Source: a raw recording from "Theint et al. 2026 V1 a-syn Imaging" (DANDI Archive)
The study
The authors inject primary visual cortex (V1) of Thy1-jRGECO1a mice with alpha-synuclein pre-formed fibrils, which seed aggregates like those in Lewy body dementias, or with a control solution, and image the awake mice through a cranial window over the following months.

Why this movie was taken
It is one of many recordings, of spontaneous activity or during drifting gratings, at different times after injection. Here mouse 594, awake and head-fixed, faces a black screen 6 months after injection; the file does not say which injection it got. Two-photon imaging, upper layers of V1. jRGECO1a, a red calcium indicator, brightens in neurons and their processes when they fire; aggregates are not reported. Left: fluorescence, fixed contrast. Right: same field, dF/F against each pixel's 30th percentile in this clip, smoothed, dim pixels damped, 0% (black) to +69% (white); faint flickering grain is photon noise. Pixels 1.1 µm. An excerpt (raw frames 1135-1734 of 3000, 10 Hz), 4 averaged per frame, so 0.4 s per frame, 0 to 59.6 s. Frames were rigidly aligned; motion in depth remains, bleaching is uncorrected. No stimulus events. The picture may be rotated or mirrored.

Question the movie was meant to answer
Which neurons and processes change in brightness without a visual stimulus, when, how often and how strongly, and are any changes shared across the field?

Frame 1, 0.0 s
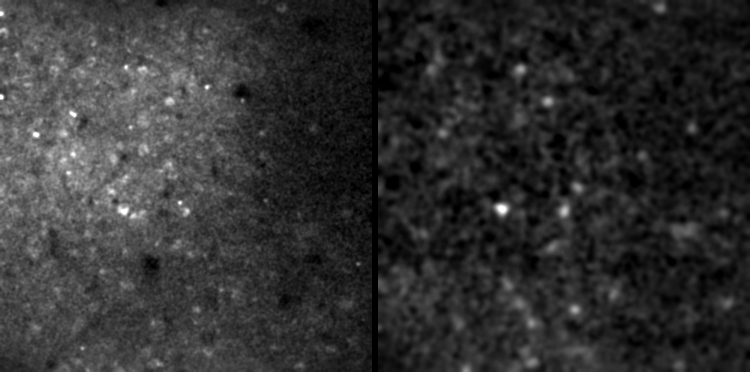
These are upper-layer neurons of mouse visual cortex, probably mostly excitatory pyramidal cells given the Thy1 promoter, embedded in a dense felt of dendrites and axons. When a neuron fires, voltage-gated channels admit calcium, jRGECO1a binds it and brightens, and the signal fades as calcium is pumped out. It fades fast: in V1 of Thy1-jRGECO1a lines the half-decay after visual responses was 0.11-0.18 s under anaesthesia (PMC6181368), less than one frame here. Without a patterned stimulus, firing should come from recurrent, thalamic and arousal-related input. In other work, seeded alpha-synuclein disturbs synapses; here the injection is unknown and aggregates are invisible, so only the activity can be read.

At the start, one compact, soma-sized source is well above its own baseline and a few others are raised more weakly; several coincide with bright bodies in the fluorescence image. The neuropil is raised too, by about 6-10% in every quarter of the field, so these somata may be firing within a shared lift. Several very bright puncta show no matching dF/F. They are probably indicator trapped in lysosomes, known in these lines (PMC6181368), or lipofuscin, and cannot be called aggregates. Dark round gaps are probably vessels. One side of the field is dim, so quiet there is weaker evidence of silence.

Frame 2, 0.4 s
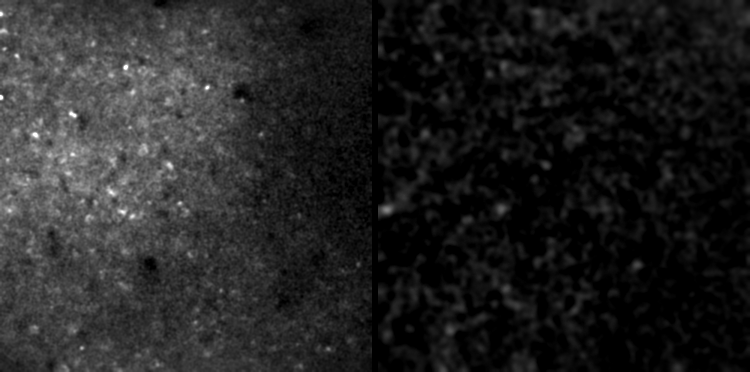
Firing and the neuropil lift subside together within 0.4 s. The brightest cell drops to a weak remnant, the scattered weaker sources sink almost into the grain, and the neuropil falls by about 7% across the field. With a half-decay below 0.2 s in this mouse line, jRGECO1a can lose most of its signal in one 0.4 s frame, so a pause in firing is enough to explain the drop. Somata and neuropil falling in step suggests that a drive they share has weakened, for example recurrent or arousal-related input.

Some small bodies look different in the fluorescence image, so the awake mouse's brain may also have moved slightly in depth. The long-lived puncta, which do not follow firing, keep their contrast, so a large shift is unlikely and the opening sources remain plausible firing cells. A faint new spot at the field's edge is too weak to count as firing.

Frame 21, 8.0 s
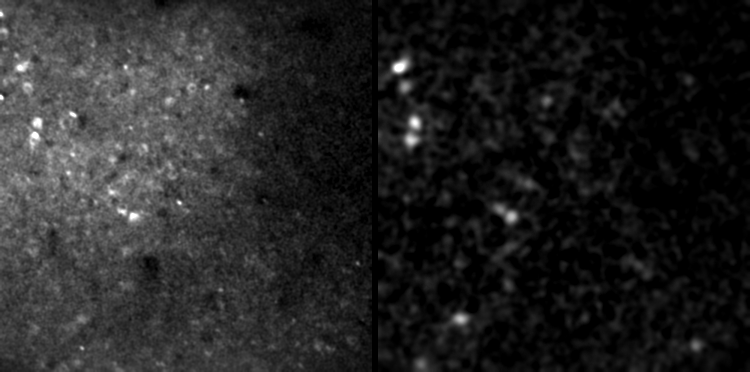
A small, scattered group of neurons fires within about 0.4 s of one another by 8.0 s, after several seconds of sparse activity. At 7.6 s three sources surge: one side cell, a lower central cell and a soma near the large vessel, which is already down again at 8.0 s. By 8.0 s they are joined by the side cell's neighbour, another pair on that side and an isolated cell. The side cell had also been strong at 6.4 s and weaker at 6.8 s, so it probably fires repeated bursts rather than one slow build-up. Shared recurrent or arousal-related input could recruit such a group, but one coincidence cannot show that.

The neuropil peaks near 4.8 s, sinks by 5.6-6.0 s, dips again at 6.8 s and recovers by 8.0 s. The tissue really did move at 5.2-5.6 s: the long-lived puncta lose nearly 40% of their contrast and two bodies appear beside the vessel, so that bright pair is not secure firing. By 8.0 s the puncta are back, which makes firing the better reading for this group.

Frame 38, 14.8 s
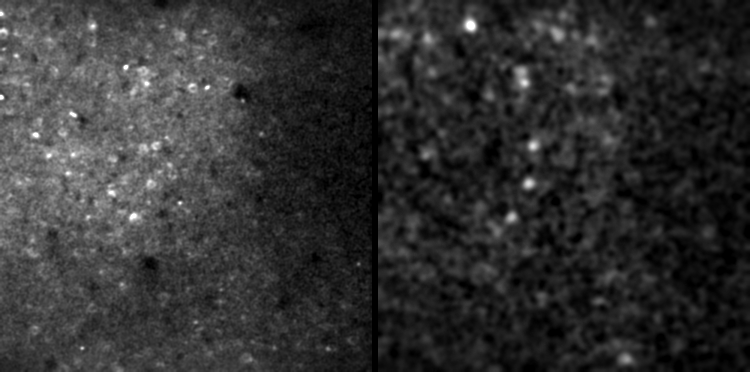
After the 8.0 s event, single neurons and pairs take turns, then a wider set is active on a raised neuropil background. One side cell is still strong at 8.4 s and halved by 8.8 s, so it fired longer than its neighbours. Two lower central cells surge together at 12.0 s, another near the corner and a central one at 12.4 s, a further central cell at 12.8 s and a soma near the large vessel at 13.2 s. Each is largely down within one to three frames, as jRGECO1a's fast decay predicts after a brief burst. At 14.8 s about 13 sites are raised, among them three central cells and a soma near the field's edge, while the side pairs from 8.0 s stay quiet. Membership therefore changes between events.

The neuropil lifts slightly at 11.2 s and more clearly at 14.8 s, by 6-9%, most in the half where the edge soma lies. Many long-lived puncta keep their contrast, which argues against a large depth shift and fits shared synaptic or arousal-related input to many dendrites and axons, with only some somata firing strongly.

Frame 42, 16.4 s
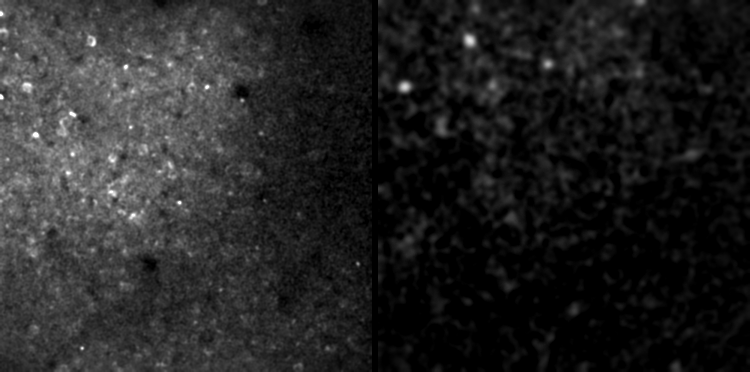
One neuron now gives the strongest transient so far. The lowest of the three central cells raised at 14.8 s surges by 15.2 s, then fades stepwise in the same place to a trace by 16.4 s. jRGECO1a alone would fade faster, so the cell probably kept spiking at a falling rate for about a second.

Activity then turns over among other cells. A soma near the field's edge, next to the brightest source at 14.8 s, brightens by 16.0 s and stays up; its ring shape fits indicator excluded from the nucleus. Another, faintly raised earlier, strengthens by 16.4 s. Two further cells peak at 15.6 s, though a long-lived punctum dims then and recovers, so a little depth motion may add to them.

The neuropil drops by 15.2 s, lifts at 16.0 s and sinks again within 0.4 s, with the puncta as sharp after the second fall as before. That speed is within jRGECO1a's reach, so brief waves of shared input remain the likelier cause. The strongest somata mostly take turns within them.

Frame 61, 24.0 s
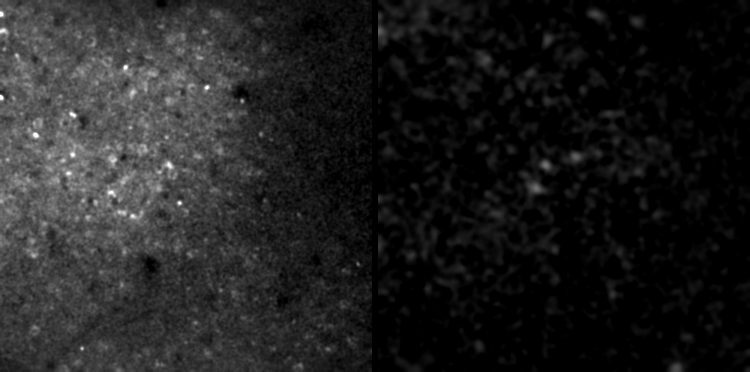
Spontaneous firing stays sparse and staggered, with a run of strong single-cell transients from 20.4 to 23.2 s. By 17.6 s the three leading sources have faded to near baseline, and little rises through 20.0 s except a few weak cells and one near the field's edge at 18.8 s. A soma near another edge surges at 20.4 s. A lower central soma, weak then, is strong from 20.8 to 21.6 s, three frames running, so it probably fires repeatedly, and is gone by 22.0 s. In that same frame a central soma reaches the display ceiling; this cell also rose at 12.8 and 15.6 s. It is fading by 22.4 s, and the soma near the large vessel becomes the strongest source at 22.8 s and is near baseline by 24.0 s. The ring-shaped edge cell from 16.4 s does not return strongly.

The neuropil varies by only a few percent, and one punctum dims briefly while others stay sharp, so small depth motion may contribute little. No shared network event stands out. By 24.0 s only weak central sources remain.

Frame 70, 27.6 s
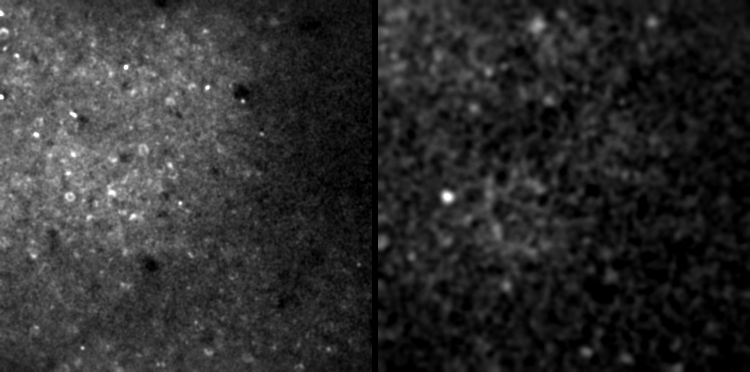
Individual neurons fire strong transients, and three start in the same frame. At 24.4 s a cell near the field's corner, a central cell and a third nearer the vessel side surge together. The two others are down by 24.8 s, while the corner cell stays high, dims at 25.2 s and is nearly gone by 25.6 s, so it probably kept firing for most of a second. Two neighbouring central cells rise more weakly from 24.8 to 25.2 s. By 25.6 s the soma near the large vessel surges again, falls to a trace by 26.4 s and partly recovers at 26.8-27.2 s, probably a second, smaller burst. Another, faint at 27.2 s, surges by 27.6 s; its ring shape, with a dark nucleus, supports calcium entry into a soma. Apart from the 24.4 s trio, the strongest transients do not coincide.

The neuropil lifts broadly at 27.6 s, by about 5%, while the long-lived puncta keep their contrast. That favours shared synaptic or arousal-related input over tissue movement, although rings also look a little crisper.

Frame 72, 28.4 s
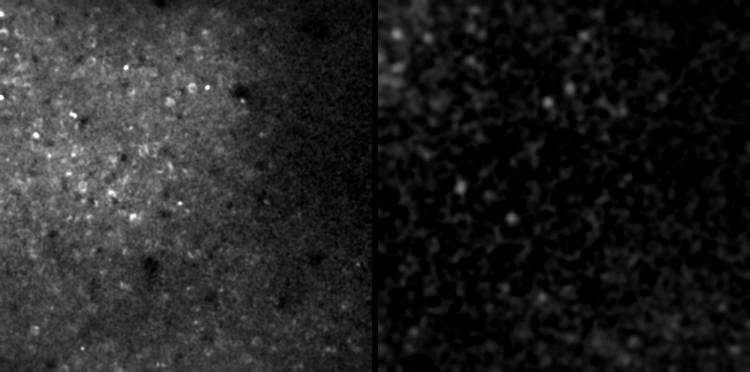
The burst at 27.6 s ends and another neuron takes over. The strongest ring-shaped soma is back near baseline by 28.0 s and its ring is hardly visible, as expected when a cell that is bright only while firing falls silent: 0.4 s is more than two half-decays of jRGECO1a in this mouse line. The same site had surged at 12.0 s, and nearby puncta keep their contrast, so a brief burst is a better reading than a shift in focus.

A ring-shaped soma beside a steady punctum near the large vessel then surges by 28.0 s and dims by 28.4 s with its ring still in place, which suits another short burst followed by calcium clearance. By 28.4 s three other somata are modestly raised: one beside this cell, one next to the silent ring and one central.

The neuropil falls in two steps, leaving a weak glow in one corner. The drop is only about 5%, with the puncta still sharp, so waning shared input is enough to explain it.

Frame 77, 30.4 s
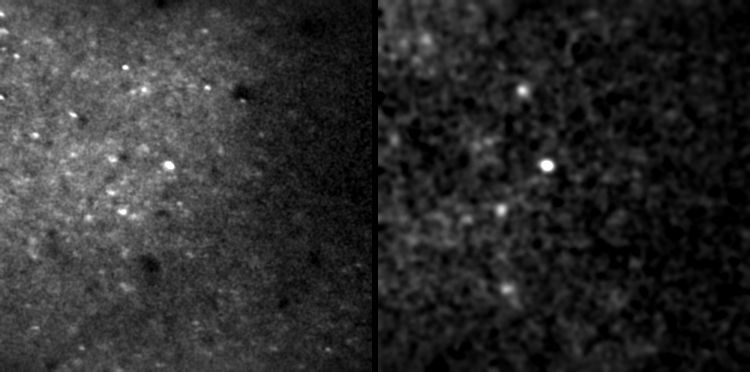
Neighbouring neurons near the large vessel fire in overlapping bursts, then activity passes to other cells. The soma next to the ring-shaped cell of 28.0 s peaks at 28.8 s and lingers to 29.6 s; the ring-shaped cell surges again at 29.2 s, with its ring intact, and is a trace by 29.6 s. These staggered peaks are hard to explain by one tissue movement and suit repeated spike bursts. A ring-shaped soma at the field's edge builds from 28.8 to 29.6 s, as expected if its firing rate climbs, and then fades.

By 30.0 s a central cell appears and by 30.4 s becomes one of the strongest sources so far, while three others rise less. It is the cell that surged at 15.6 and 22.0 s, when the tissue was steady, so firing is likely. The neuropil had sunk at 28.8 s and now lifts. At 30.4 s, however, the long-lived puncta lose about a fifth of their contrast and earlier rings blur, so the tissue has shifted in depth; part of the signal in all four cells could come from that shift.

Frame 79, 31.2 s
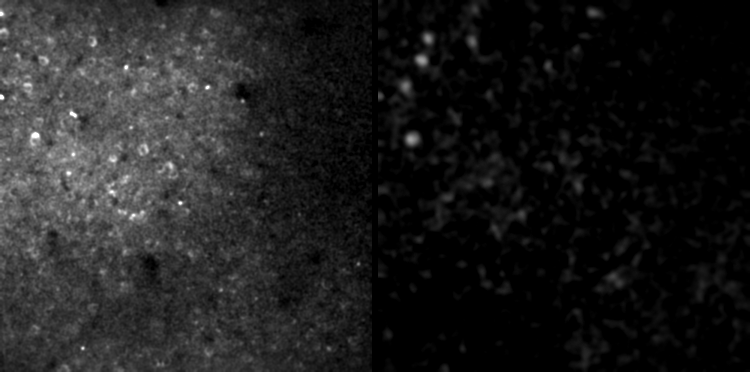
The central cell falls silent and the cortex settles towards quiet. It drops from one of the strongest sources to near the grain by 30.8 s, which is within reach of jRGECO1a's sub-0.2 s half-decay, and the other three raised sources fall with it. The optical section is also returning to its usual depth: puncta that had blurred at 30.4 s regain their contrast and ring-shaped somata are sharp again by 31.2 s. A real burst, exaggerated by the brief displacement, remains the likeliest account of the 30.4 s signal.

A handful of cells on the field's better-sampled side is modestly raised by 31.2 s, two of these sites having already shown signal at 30.8 s. Their baseline was set mostly at this usual depth, so return to focus alone should not lift them above it; weak firing is plausible. The neuropil meanwhile sinks in two steps, from about 5% above to 4% below its usual level. With the picture now steady, that probably reflects a real loss of activity among dendrites and axons.

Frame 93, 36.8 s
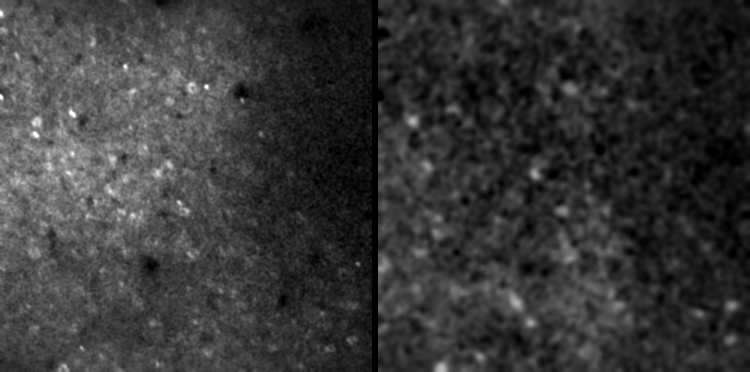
The neurons pass through a deep lull, resume with staggered transients, and end in the broadest neuropil rise so far. From 32.0 to 32.8 s almost nothing is raised and the neuropil sits 7-9% below its usual level while the puncta are at their sharpest, so this is genuine quiet. The neuropil then climbs to about 3% above that level by 33.6 s. At 34.0 s a soma below the central cluster surges and tapers through 35.2 s; a second soma is strongest at 34.4 s and weaker at 34.8 s. The strongest transient belongs to a cell near the far corner of the sparser side: it appears at 35.2 s, surges at 35.6 s and is almost gone by 36.0 s, a brief burst.

By 36.8 s the whole field lifts by about 12% in one frame, with a dozen sites above it. Several long-lived puncta lose contrast, so the tissue has moved a little. But the larger movement at 5.2-5.6 s came with a fall in the neuropil, so movement alone is a poor explanation. A burst of arousal-related or recurrent input, perhaps accompanying a body movement, is likelier.

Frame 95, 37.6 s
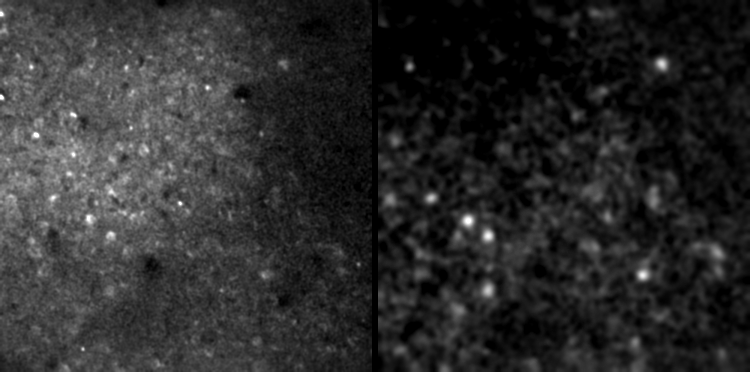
The network reaches its most active moment yet. At 37.2 s the neuropil stands about 9% above its usual level in one half of the field and 18% in the other, and 33 sites rise at least 22% above their surroundings, more than double any earlier frame. By 37.6 s the glow has dropped widely, almost to baseline in one corner, and 17 sites remain. jRGECO1a is fast enough for so steep a fall once shared input stops.

Two neighbouring cells below the central cluster and two on the dim side rise at 37.2 s and strengthen by 37.6 s while the neuropil falls, so they are not simply riding on the background and probably fire longer bursts. The strongest source at 37.2 s fades to a weak remnant.

Some ring-shaped somata of 36.8 s have disappeared and compact bodies appear at the brightest sites, so a small depth shift probably adds a few apparent sources. The much larger shift at 5.2 s raised only about ten, however, so most of this recruitment is probably real, and shared recurrent or arousal-related input is the best explanation.

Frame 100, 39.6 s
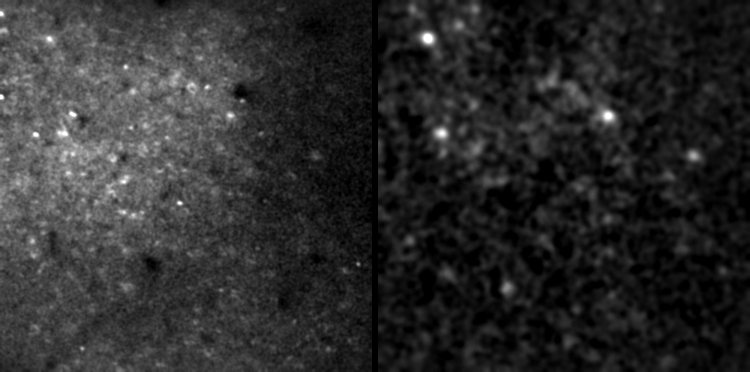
The shared activation continues to about 38.4 s and then subsides. The neuropil recovers to about 8% above its usual level at 38.0 s, with 20 or more raised sites at 38.0 and 38.4 s. The upper of the two neighbouring cells strengthens at 38.0 s and stays strong at 38.4 s, with a ring-shaped soma now visible, while its neighbour and the dim-side cells decline more slowly than the indicator would alone. Different time courses suit separate spike trains. By 38.8 s the number of raised sites has halved and the neuropil is lower, while the puncta keep their contrast, so firing has probably waned as the shared drive did.

From this lull other cells emerge. A soma near the large vessel surges at 39.2 s with a faint short process, probably a dendrite, and is largely gone by 39.6 s, as a brief burst would be. Three different somata then stand out strongly, one of them beside the vessel. Puncta dim slightly and the picture changes in this last step, so some depth motion accompanies the handover and could exaggerate it.

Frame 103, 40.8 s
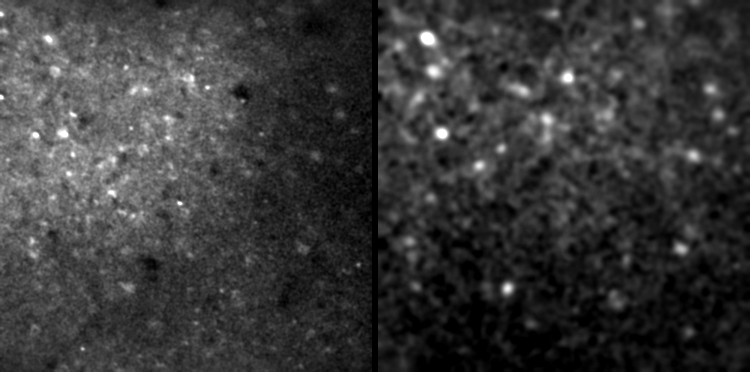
The neurons enter a second busy spell, with separate cells firing on their own schedules over a neuropil rise concentrated in one half of the field. By 40.8 s that half is 15-19% above its usual level and the other 4-6%, with 27 raised sites. A regional rise of this kind fits recurrent or arousal-related input better than a change in illumination or a uniform movement. The three somata left open at 39.6 s behave like firing cells: the one beside the vessel declines over four frames, slower than jRGECO1a alone, so its firing tapers, while the other two persist and strengthen.

A new soma surges at 40.4 s and is weaker at 40.8 s. It lies just beside the ring-shaped cell near the large vessel, about one cell diameter away; the ring-shaped cell itself shows little signal. The new ring appears as the older one blurs, so a small depth shift contributes, though the size of the rise favours firing. A cell in the quieter half builds up over the same interval, probably through faster spiking, and several on the dim side are raised by 40.8 s.

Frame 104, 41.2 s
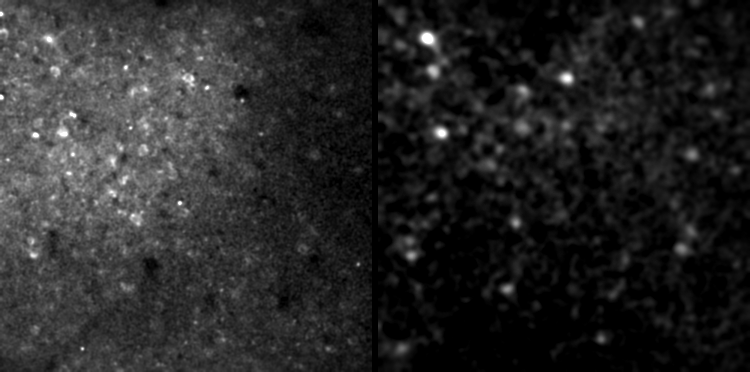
The busy spell begins to subside, from the neuropil first. Within 0.4 s the glow falls by about 8% across the field, most steeply in the half where it had been strongest, while 21 of the 27 raised sites remain. Thin axons and dendrites clear calcium quickly, so the drop suits a pause in shared input. The puncta gain contrast and rings sharpen in the central clusters, so the optical section is also returning to its usual depth, but refocusing should not darken the diffuse background.

The two cells on compact bright bodies hold their signal through this fall, as does the soma beside the ring-shaped vessel cell. jRGECO1a would have faded in that time, so all three must still be spiking, although the crisper ring of the last could add to its signal.

The quieter-half cell and two dim-side cells weaken in place, fitting the end of their bursts, and several central sources nearly vanish. A weak new source below the central cluster coincides with newly sharpened rings, so it is not secure firing.

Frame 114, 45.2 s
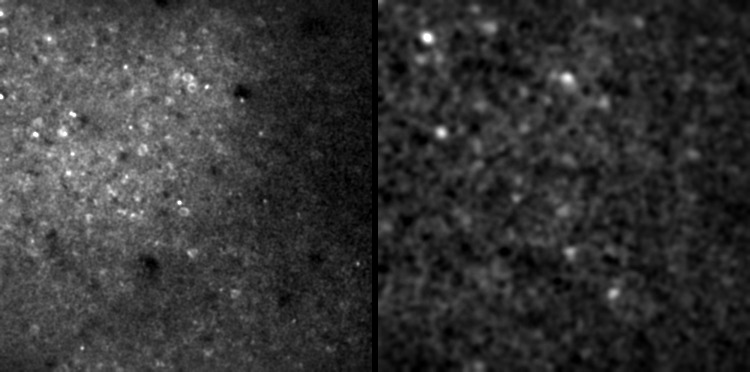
The whole network now swings between quiet and activity. At 42.0 and 44.4 s the neuropil is about 10% below its usual level in every quarter of the field and almost all sources vanish; in between it is about 5% above, and by 45.2 s about 10% above. The picture stays steady and the inert puncta keep full contrast through both troughs, so the cells have really fallen silent together, probably because a shared recurrent or arousal-related drive was withdrawn. One exception strengthens this reading: the corner cell on a compact body, active since 39.6 s, still shows clear signal at 42.0 and 44.8 s, so it fires through much of the quiet and its site has not left focus.

Within the active phases, single cells keep their own timing. A soma on the sparser side is strong from 43.2 to 44.0 s, the last remnant as the field darkens at 44.4 s, and weaker at 45.2 s. An elongated source near the dim side flashes at 42.8 s, possibly a stretch of dendrite. The soma beside the ring-shaped vessel cell returns at 45.2 s, with both compact-body cells.

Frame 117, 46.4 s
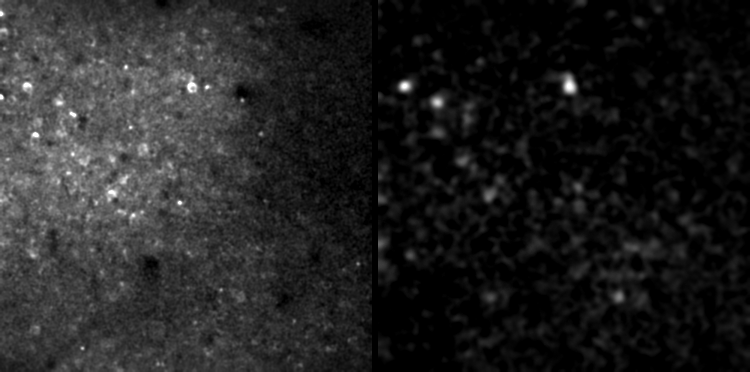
A burst of shared activity peaks and then collapses, with two neurons outlasting it. From 45.2 to 46.0 s the neuropil stays about 10% above its usual level and up to 18 sites are raised at once. The ring-shaped soma near the large vessel, whose ring is already in focus at 45.2 s, brightens at 45.6 s as its upper neighbour fades, surges by 46.0 s and stays strong at 46.4 s beside a steady punctum. A spike burst explains this better than refocusing. The soma on the other side of it flashes at 45.6 s.

A soma toward the field's edge, its ring faintly visible at 45.6 s, surges at 46.0 s and dims in place by 46.4 s. The compact-body cell fades stepwise as its burst ends.

Two edge spots and other sources come and go within 0.4-0.8 s, as brief bursts would with this indicator. By 46.4 s the neuropil has fallen by a tenth nearly everywhere. The puncta keep their contrast, so the fall is more likely a withdrawal of shared input than tissue movement.

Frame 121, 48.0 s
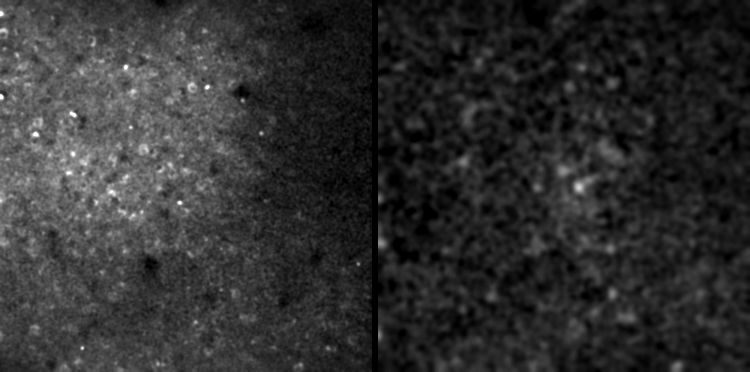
The network falls silent for almost a second and then refills. At 46.8 s no site is clearly raised, and at 47.2 s the neuropil reaches its lowest level so far, about 12% below usual in every quarter of the field. The puncta are at their sharpest and the rings of both cells that fired at 46.4 s, near the vessel and near the edge, remain visible but dim. The tissue is therefore steady, and this is a genuine shared silence rather than a loss of focus. The vessel cell's drop from strong to a trace in one frame is simply the end of its burst.

A central soma is the first to stand out, at 47.2 and 47.6 s, while the field around it is still low. By 48.0 s the strongest signal lies just beside it, at a site weakly raised at 46.4 s, so a neighbour probably takes over.

The neuropil lifts on the dim side at 47.6 s and by 48.0 s stands 4-11% above its usual level across the field, with few somata above it. With the puncta fixed, shared synaptic or arousal-related input to axons and dendrites is the best explanation.

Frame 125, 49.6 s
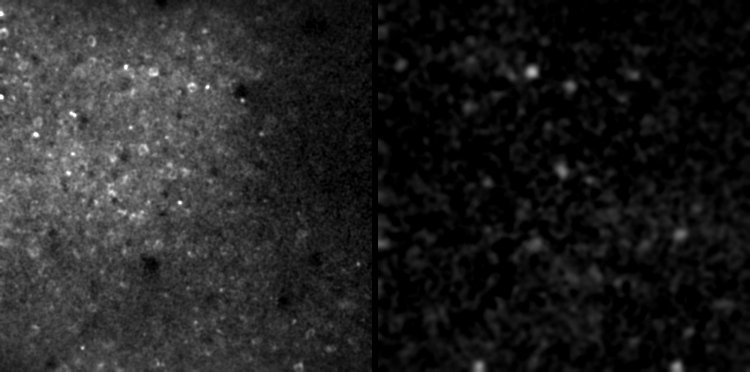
Individual neurons again brighten at different times as the neuropil rise ends. The rise persists at 48.4 s and falls by about 7% at 48.8 s, then levels off near its usual level. The puncta stay sharp and the picture is steady, so this is a decline in activity among axons and dendrites.

A cell near the field's corner appears at 48.8 s and peaks at 49.2 s while the field is falling, and is weak by 49.6 s. That timing suits a short train of spikes. A soma at the field's edge surges at 48.4 s, is weaker at 48.8 s, close to baseline at 49.2 s and slightly raised again at 49.6 s. Its ring stays in view throughout, so these changes are probably one burst and a smaller second one.

By 49.6 s a soma near the ring-shaped vessel cell surges; its faint outline was already present at 49.2 s, favouring firing. The central source of 48.0 s is a weak remnant by 48.4 s, a normal end to a brief burst, and an adjacent site rises again by 49.6 s.

